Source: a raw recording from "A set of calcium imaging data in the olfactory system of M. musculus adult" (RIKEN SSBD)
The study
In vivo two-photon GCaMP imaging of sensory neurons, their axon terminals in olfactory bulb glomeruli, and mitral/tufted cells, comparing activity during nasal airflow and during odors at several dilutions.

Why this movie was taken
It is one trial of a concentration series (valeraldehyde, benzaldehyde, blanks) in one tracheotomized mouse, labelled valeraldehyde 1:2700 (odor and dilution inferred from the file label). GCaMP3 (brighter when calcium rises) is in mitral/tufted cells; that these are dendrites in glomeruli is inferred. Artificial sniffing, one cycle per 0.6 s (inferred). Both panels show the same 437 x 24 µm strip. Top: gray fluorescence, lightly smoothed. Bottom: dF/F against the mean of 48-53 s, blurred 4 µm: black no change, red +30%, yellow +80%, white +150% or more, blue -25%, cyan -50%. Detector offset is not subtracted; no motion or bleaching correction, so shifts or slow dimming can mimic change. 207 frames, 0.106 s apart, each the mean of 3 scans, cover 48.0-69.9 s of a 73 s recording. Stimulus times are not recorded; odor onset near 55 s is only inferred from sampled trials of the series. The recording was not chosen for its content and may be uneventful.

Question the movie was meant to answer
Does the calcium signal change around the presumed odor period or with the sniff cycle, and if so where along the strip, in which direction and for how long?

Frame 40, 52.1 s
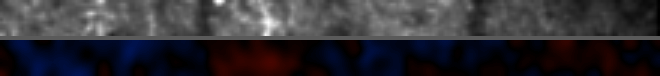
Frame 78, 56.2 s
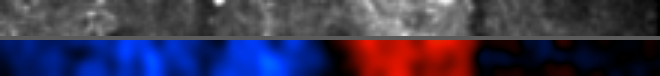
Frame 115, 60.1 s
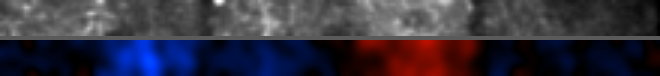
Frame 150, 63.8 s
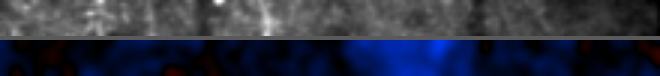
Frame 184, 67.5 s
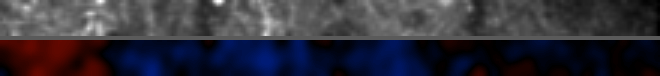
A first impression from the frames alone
Suppressed glomeruli lose sniff-locked calcium as well as tonic calcium, to different degrees. Seen: the inner far tufts stay about 15-20% low with almost no 0.6 s swing for 6-7 s. The thread's tufts are similarly low at first but keep a reduced swing and creep up to about -10%. Both swings return after about 61-62 s while the imaged structures stay in place. Inference: removal of airflow-driven excitation would take away mean and swing together, whereas purely subtractive inhibition could leave a swing. The difference suggests the odor cancels airflow drive almost fully in one glomerulus and partly in the other. Reduced GCaMP3 sensitivity at low calcium could exaggerate the loss.

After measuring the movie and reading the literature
Suppressed glomeruli lose baseline and sniff rhythm together
In one mouse, when an odor pushed calcium below its resting level in two patches of the smell-processing brain, the small calcium pulse that follows every sniff also shrank, but by amounts that the depth of the fall only partly predicts.

The tests that would decide the cause could not be run: there is no airflow-off floor, no sensory-terminal or glutamate recording, and the only odor-free trial is not clean. What follows is description plus inference from one mouse and one strip.

Five patches of mitral/tufted dendrites pulse with the 0.6 s artificial sniff. Around 55 s one patch (G4) is excited, and two others (G2 and the bright-thread patch, G3) drop below baseline for six to seven seconds. G2 falls 28% and keeps about 20% of its swing; G3 falls 23% and keeps about 44%; both recover. Motion, saturation, bleaching and scan averaging do not explain it, and G3's residual pulse sits on its own thread. Averaging over unsynchronised dendrites is untested.

Mean and swing fall together in 8 of 8 glomerulus-trial pairs (two patches, four odor trials) and in 1 of 2 patches in the nominal blank, where a G1 rise suggests residual odor. The 'different degrees' are real in this trial but not a fixed trait: G2 loses more in three odor trials and less in one.

The depth of the fall predicts the loss only partly. Pooled windows correlate (r = 0.84 and 0.81), but at the same depth G2 keeps 17% in one trial and 57% in the blank, and G3 keeps most in its deepest odor trial. G1's early dip shows no clear swing loss. G3 gains mean without swing after benzaldehyde in 3 of 3 trials.

So the claim that odor cancels airflow drive, almost fully in one patch and partly in the other, is not settled. A slow indicator summing a transient every 0.6 s builds a standing level, and measured decays roughly predict the swing-to-mean ratio seen, if the lowest level is the floor. Any cut in sniff-driven firing would then remove both, at the receptor, the nerve terminal or by lateral inhibition. Subtraction with a nonlinear indicator also remains possible. G2's fall in the blank without G4 excitation suggests G4 is not required. G3's residual pulse comes later in two of three odor windows, by less than one frame; this is a lead only.

The likely source, Iwata et al. 2017, was not available to me. The nearest opened paper, PMC8059884, already links calcium suppression to reduced glutamate, and PMC6597857 shows suppression of ongoing activity. What is left is a measurement of baseline sniff swing during suppression, an expected consequence of known suppression. Glutamate imaging of the same patches with airflow off would decide the mechanism.

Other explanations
Causes of the reduced drive; these overlap and are not separated by the data.
1. Odor inhibition of airflow-driven sensory neurons (first reader). About 30%. For: G2 falls within the first odor sniff, no lag visible at 0.1 s; G2 falls in the blank without G4 excitation. Against: no input recorded; excited glomeruli are next door; incomplete proportionality.
2. Inhibition from other glomeruli (periglomerular, granule). About 40%. For: G4 excited in 4 of 4 odor trials. Against: not in the blank; G1 is not excited by valeraldehyde. Unseen glomeruli could supply it.
3. Subtractive inhibition with intact sniff input, flattened by GCaMP3 or spike threshold. About 25%. The power of swing against height above floor runs 0.65-1.2 in this trial by patch and assumed floor, so the test is inconclusive. G3's large residual suits it.
4. Loss of synchrony between dendrites in a patch: untested, and would not by itself lower the mean.
5. Motion, bleaching, leak: under 3%.
6. Airflow change at valve switching: about 5%. G4 and G5 keep pulsing; G3 and G4 pulse normally in the blank.

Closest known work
Nearest opened: PMC8059884, Moran et al. 2021. Same: odor lowers M/T glomerular calcium below baseline; calcium suppression was nearly always accompanied by glutamate suppression (abstract), although the results also allow interglomerular inhibition. Left as new: only the measured baseline sniff swing during suppression; I found no such measure in the passages read.
PMC6597857 (opened): inhalation-linked M/T suppression, apparent when ongoing activity is high; 0.25 Hz, phasic dips.
PMC8578712 (opened): suppressive GCaMP6f responses in M/T tufts, read as inhibition of ongoing spiking; persist after GABA-B block.
PMC6474342, Economo et al. 2016: probably closer, not in the open collection, not read.
PMC7335155 (opened): antagonism in sensory neurons, inhibitory responses noted; not sniff swing.
PMC13116878 (opened): basal glomerular activity partly set by airflow.
PMC3610170 (opened): sniff-locked M/T GCaMP2 signal also in non-responding areas.
PMC11908152 (opened): concentration-dependent M/T suppression; no sniff-swing passage found.
PMC7378796 (opened): sniff-locking with and without odor across states; PMC7329849 and PMC5179112 opened, less close.

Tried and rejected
- Neighbour leak for G3's residual: rejected by profile and phase.
- Motion: at most 0.1 original px in the main movie; up to 0.55 px in a single frame of Bz 1:8100.
- Noise: off-frequency lock-in about an eighth of G3's residual, a third of G2's.
- Proportional against subtractive: inconclusive.
- One line of swing against mean: not upheld trial by trial.
- Fixed difference between the patches: rejected, reverses at Bz 1:300.
- Concentration series: only three Bz dilutions, one trial each; G2 suppression is weakest at the strongest Bz.
- Phase shift: windowed only for valeraldehyde, blank and Bz 1:2700; no confidence interval.

